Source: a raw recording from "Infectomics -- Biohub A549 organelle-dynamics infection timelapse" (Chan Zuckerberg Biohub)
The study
The archive collects 3D timelapses of live A549 human lung adenocarcinoma cells carrying fluorescent reporters, uninfected or infected with Zika or Dengue virus, on a light-sheet and label-free microscope. For this marker there are 16 Zika fields (well B2) and 4 uninfected control fields (well A2).

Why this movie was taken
It is one of the Zika fields (MOI 5), recorded as part of a systematic collection and not chosen for what it shows. Left: fluorescence, green = SEC61B (endoplasmic reticulum), magenta = pAL17 (viral infection reporter). The archive labels the wells G3BP1; SEC61B is inferred from the plate name and signal pattern. From general knowledge, such sensors are anchored in the endoplasmic reticulum and move into the nucleus when cut by the viral protease. Right: label-free phase, same field, one plane. 67 frames, 30 min apart, 3 to 36 h after infection (taking the archive's hours post perturbation as the first frame); 0.227 µm per pixel. Fluorescence is a projection that may miss some cell depth, at gamma 0.7 and fixed contrast; bright parts can saturate. Bleaching, drift and focus are uncorrected. Fields of one well may overlap.

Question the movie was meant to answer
Do the reporter signal, the endoplasmic reticulum and cell shape change during Zika infection, and if so when and in which cells?

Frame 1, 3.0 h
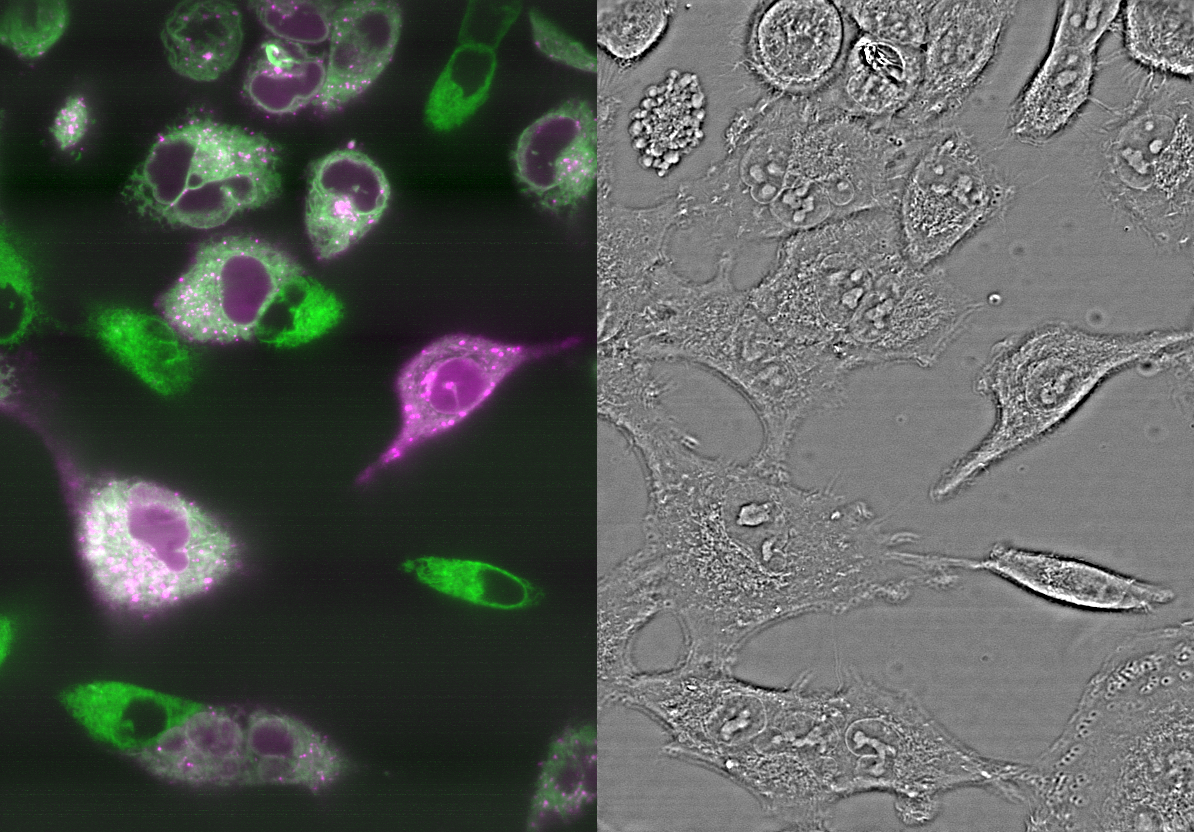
These A549 lung carcinoma cells carry a tagged SEC61B, a subunit of the translocon through which new proteins enter the endoplasmic reticulum (ER), so it outlines the nuclear envelope and the ER network spreading from it. Zika uses this same membrane: in other work, its genome is translated there, the NS2B-NS3 protease cuts the viral polyprotein, and the ER is folded into replication sites. The pAL17 sensor probably sits on the ER until that protease releases a fragment that enters the nucleus, so the test is whether nuclear signal rises, and whether ER and shape change with it.

At 3 h most cells look intact: they are spread, with prominent nucleoli in phase and a fine SEC61B network reaching the periphery. Sensor expression is uneven. Several SEC61B-bright cells have almost none and may be unable to report infection, whereas others carry it in the cytoplasm, in puncta, and already weakly in the nucleus. A spindle-shaped cell is the brightest, nucleus included. Because protease should still be scarce, I read this as baseline leak or overexpression rather than infection, so each cell must be judged against its own start. Large, lobed or multiple nuclei, and one shrunken, blebbed, probably dying cell, also predate any likely viral effect.

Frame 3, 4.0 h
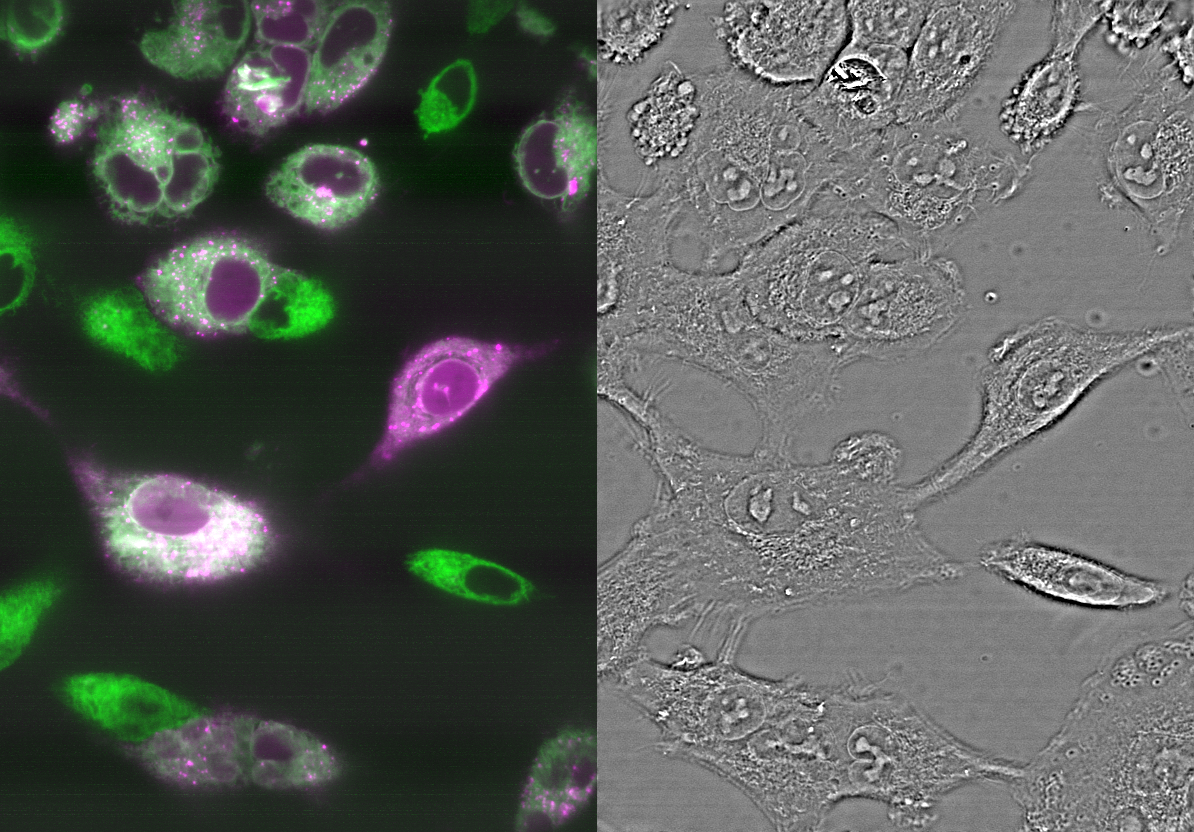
The cells are still moving, changing shape and probably cycling, with no convincing sign of viral protease activity. Nuclear sensor stays near its starting level in the spindle-shaped cell and in the punctate cell beside an ER-bright neighbour. The large sensor-rich cell has a somewhat brighter nucleus, but its cytoplasm brightened too as its body drew together and its nucleus became a smoother oval, so thicker cell overlap could explain this.

One smooth, round cell at 3 h, with no clear nucleus in SEC61B, blebs at 3.5 h and is flatter and spread by 4 h. Recovery argues against death; mitotic exit is more likely, though I cannot resolve two daughters. A narrow ER-bright cell instead contracts and becomes ragged at its edge, through either retraction or early injury.

The spindle cell extends its tail to the large cell, which ruffles and withdraws a process from another neighbour. SEC61B networks and nuclear envelopes otherwise persist, so ordinary motility explains most of this remodelling.

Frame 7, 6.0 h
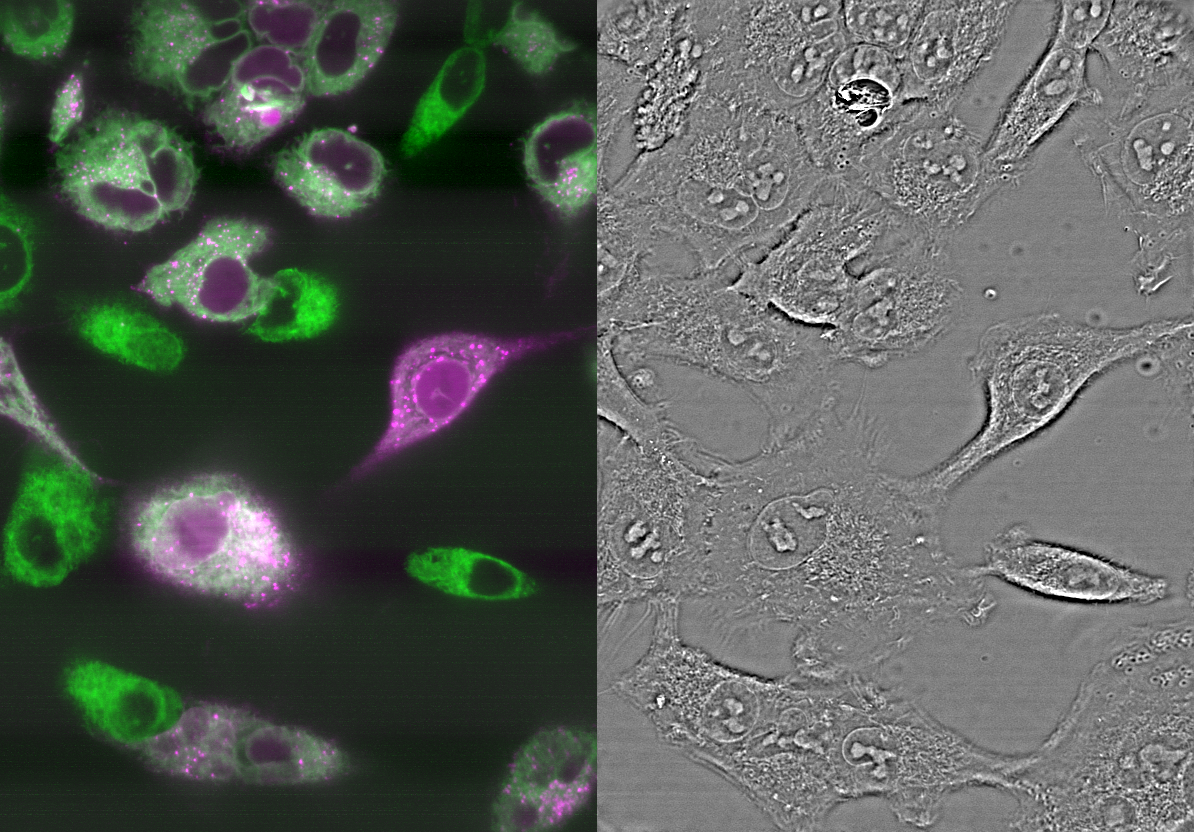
Between 4 and 6 h, the cells mainly remodel their edges and contacts, still without convincing Zika protease activity. In the punctate cell, the body pulls in beside its ER-bright neighbour, carving a notch into its SEC61B network by 5.5 h. By 6 h it has a pointed trailing side and thick, sharply contrasted edges in phase. Its nuclear sensor does not clearly rise, so actomyosin-driven retraction is likelier than infection injury. The large sensor-rich cell loses its tapered process and gathers sensor to one side of its nucleus, whose signal stays near the 4 h level, supporting the overlap explanation. Sensor puncta in the spindle cell become more prominent by 5.5 h without sustained nuclear gain, perhaps through aggregation or endolysosomal turnover.

The narrow ER-bright cell beside the crowded cluster, ragged at 4 h, elongates by 5 h and keeps an intact ER, so reversible retraction fits better than early injury. Within the cluster, the cell that was round at 3 h and blebbing at 3.5 h flattens into one body holding two or three SEC61B-rimmed nuclear profiles by 5 h. Mitotic exit without complete cytokinesis fits this best, and so early it probably reflects existing instability rather than virus.

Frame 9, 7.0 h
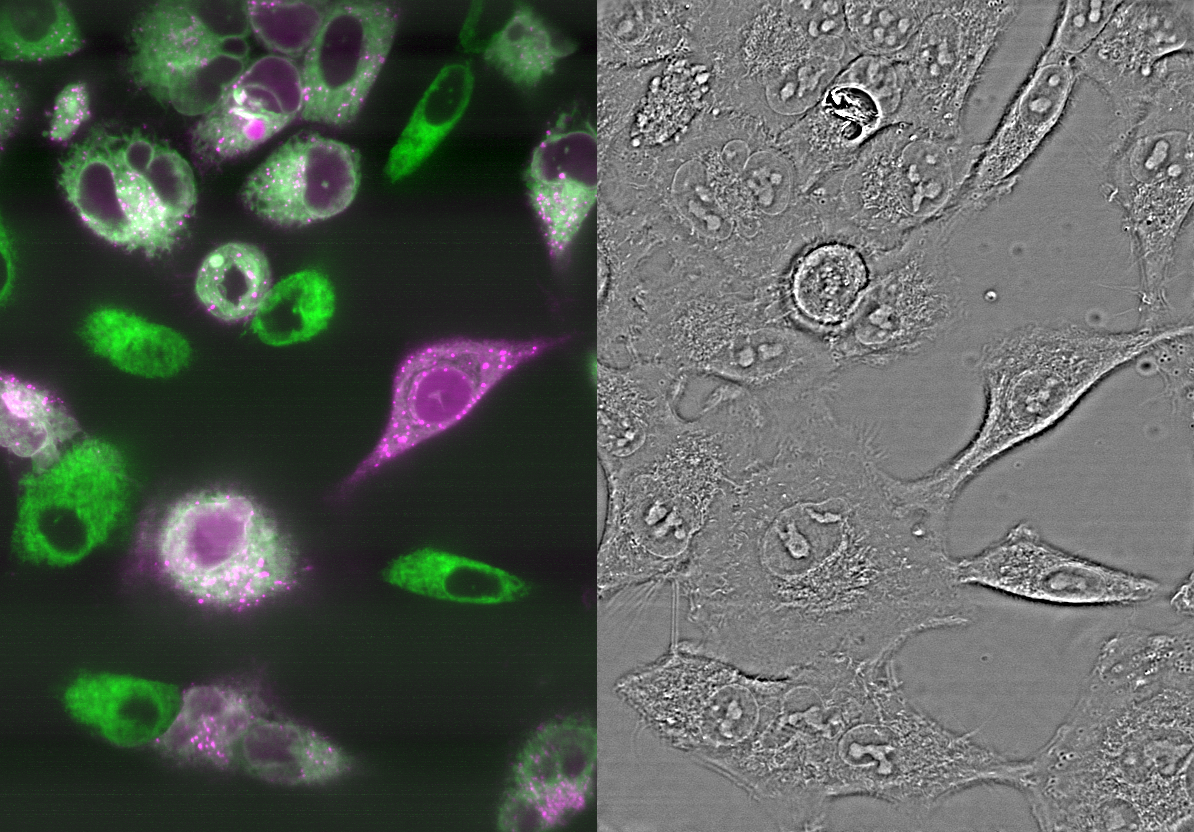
The punctate cell is probably entering mitosis. It draws in its edges by 6.5 h and becomes a smooth sphere by 7 h, while its oval nucleus gives way to a smaller, ragged central space without a clear nuclear rim. The diffuse nuclear sensor also disappears, as expected if the envelope opens and the contents mix with cytoplasm; the space is probably condensed chromosomes excluding a SEC61B-rich shell of ER. Apoptosis remains possible without resolved chromosomes or daughters, but the smooth surface and absence of blebs argue against it. The compact SEC61B-bright body is probably packed ER, which alone does not indicate viral replication. The contraction I attributed to retraction at 6 h may therefore have been the start of mitotic rounding.

The spindle and large sensor-rich cells show no sustained nuclear gain, although the latter redistributes its ER and sensor more evenly around the nucleus. A sensor-bright cell body moves in at the field's edge, so its appearance is migration, not new reporter activation.

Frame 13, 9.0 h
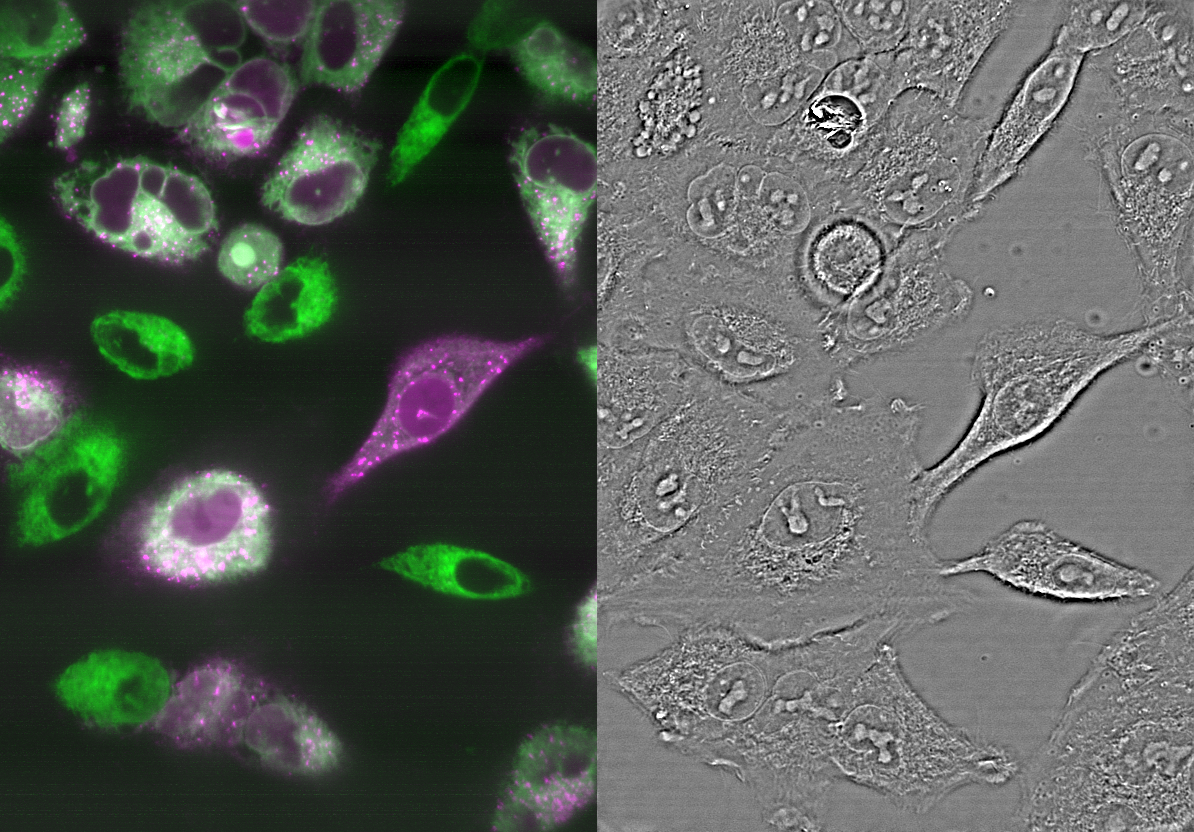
The rounded punctate cell is probably delayed in mitosis: it stays smooth and spherical from 7 to 9 h without a visible furrow or daughters. Its central ER-free space becomes narrow and curved by 8 h, then is lost by 8.5 h, perhaps as the chromosomes turn or leave the imaged depth. Its SEC61B-rich body meanwhile grows into a large, smooth sphere. Packed or aggregated ER protein could explain this, but that progressive change makes stress or early death more plausible than at 7 h; a viral cause remains unproven.

An ER-bright cell shows a clear nuclear outline by 9 h, but its nucleoli were already visible in phase, so its nucleus probably moved into view rather than reformed. The multinucleate cell spreads its nuclei within a continuous SEC61B network. The spindle cell's nucleus stands out more mainly as its cytoplasmic sensor dims, and the large sensor-rich cell shows no clear nuclear gain, so protease activity remains undetected.

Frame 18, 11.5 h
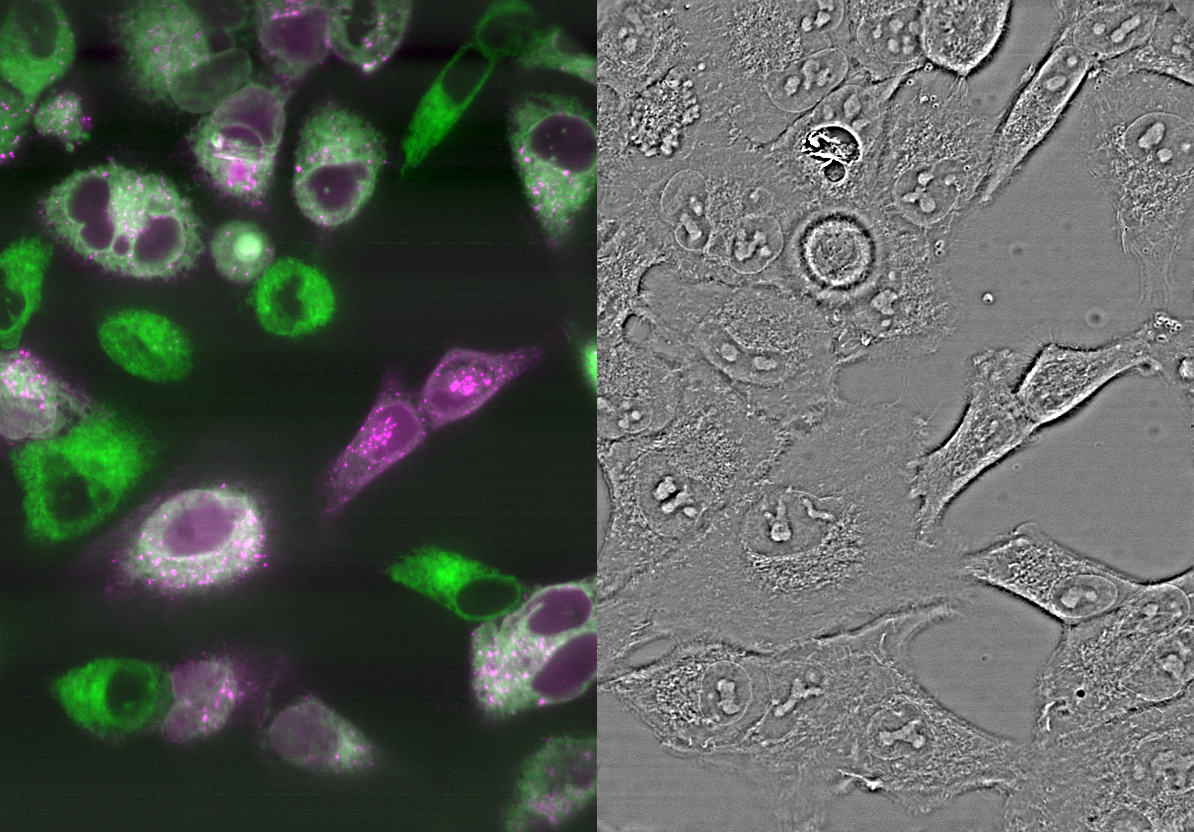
The spindle cell divides, showing that at least this cell can complete mitosis at this stage. By 9.5 h its nuclear rim and nuclear sensor pool are gone, leaving a ragged sensor-poor area that is probably condensed chromosomes. It rounds by 10 h, is two daughters by 10.5 h, and by 11.5 h both have respread with nuclear outlines back. The daughters' sensor puncta cluster beside or over the nuclei, probably as endolysosomes or aggregates gathered near the centrosome. Diffuse nuclear signal returns without exceeding the mother's level, so this is envelope breakdown and reassembly, not evidence of Zika protease.

Against this division of about 1.5 h, the punctate cell, still spherical after 4.5 h with its SEC61B-rich body, now looks arrested or dying rather than briefly delayed; whether infection is responsible remains unknown.

A sensor-positive cell with at least two nuclear profiles spreads against another narrow ER-bright cell, which borders the gap near the spindle cell's daughters. Its nuclei stay darker than its cytoplasm, and the large sensor-rich cell shows no sustained nuclear gain.

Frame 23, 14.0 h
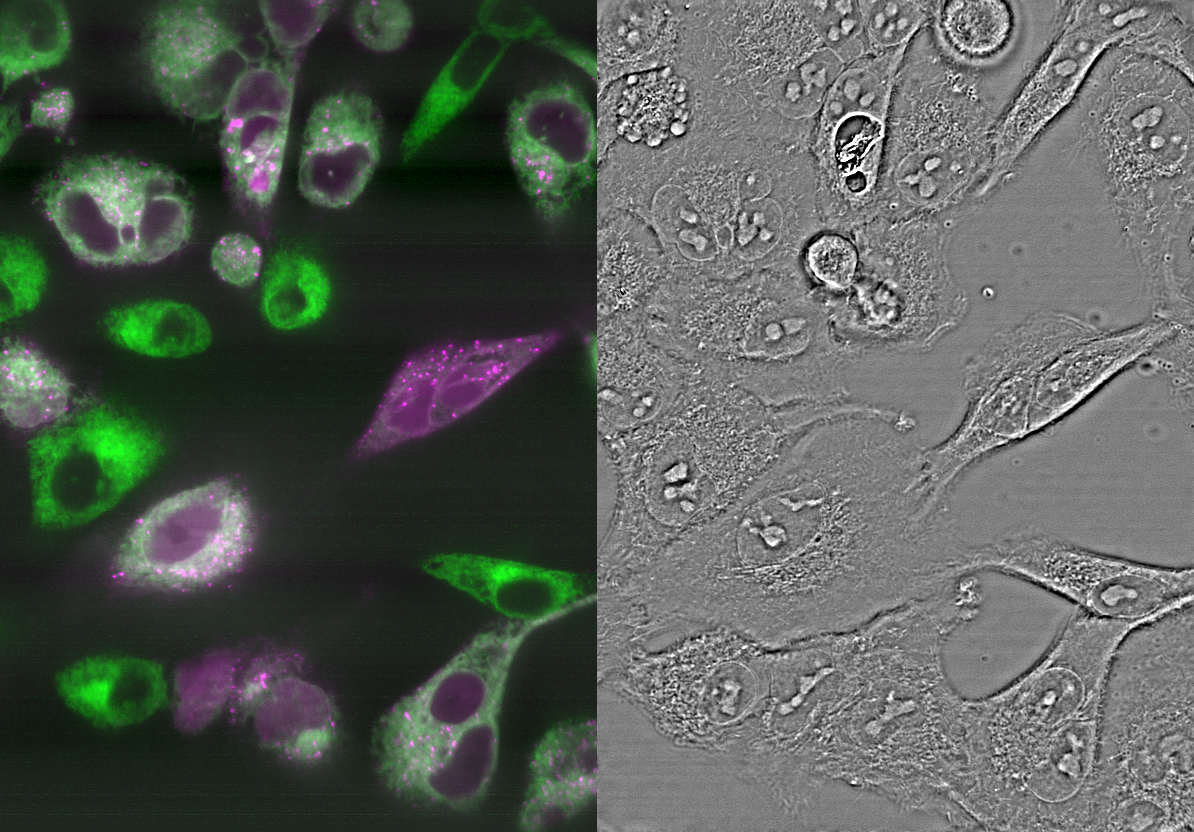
The punctate cell leaves its rounded state after about five hours, and violently. By 12 h its smooth sphere has broken into blebs and lobes and its SEC61B-rich body is gone. Two bodies then lie side by side: one regains a smooth, round outline by 13.5-14 h, while the other keeps blebbing. This could be a late, disorderly cytokinesis, since blebbing is common at mitotic exit, or the start of apoptosis; neither respreading nor nuclear envelopes yet decide it, and no viral cause is shown. Another cell near the field's edge rounds by 12 h and is still spherical at 14 h, already longer than the spindle cell stayed round, so mitotic delay or early death are both possible.

The spindle cell's daughters draw together side by side, and their clustered puncta scatter without nuclear gain, consistent with post-mitotic organelle redistribution.

The two weakly labelled neighbours with large nuclei deserve watching. Their nuclei stand out gradually more as SEC61B gathers into juxtanuclear clumps, but the nuclear sensor itself is no brighter at 14 h than at 11-12 h, so ER moving off the nuclei probably unmasks it. Zika can gather central ER in this way, so the ER change may come before detectable cleavage. The large sensor-rich and multinucleate cells show no nuclear gain.

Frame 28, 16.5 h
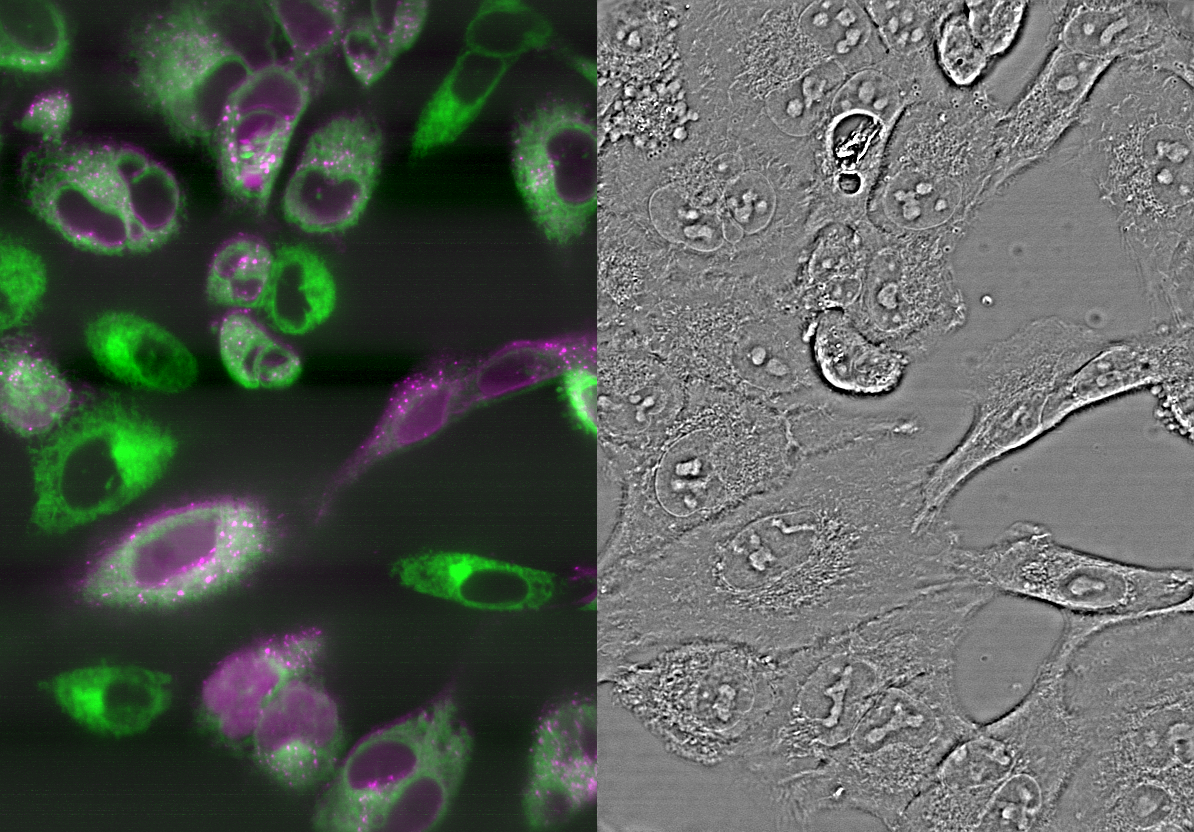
Two cells held in prolonged mitosis now complete it. Both bodies left by the punctate cell survive as probable daughters, which argues for disorderly cytokinesis over apoptosis. The round one flattens from 14.5 h and shows nuclear profiles by 15.5 h, while the other, still blebbed at 16 h, is a smooth, crescent-shaped cell by 16.5 h. Each has several SEC61B-rimmed nuclear profiles, suggesting missegregated chromosomes enclosed in separate envelopes. The cell at the field's edge, round since about 12 h, blebs at 15 h, then becomes two cells. Zika disturbs mitosis in neural progenitors in other work (PMC5180086), but large or multiple nuclei at the start point to pre-existing instability.

The two weakly labelled neighbours become the first real protease candidates: their nuclear sensor now brightens in its own right, by half or more since 14 h, as SEC61B packs between the nuclei, although the nuclei also draw together and into focus. In the sensor-poor narrow cell beside the gap, SEC61B forms a compact juxtanuclear patch, which may be replication-linked or just folded ER. The spindle cell's daughters separate and the large sensor-rich cell elongates, without clear nuclear gain; the one-sided sensor fringes at 16.5 h are channel offset.

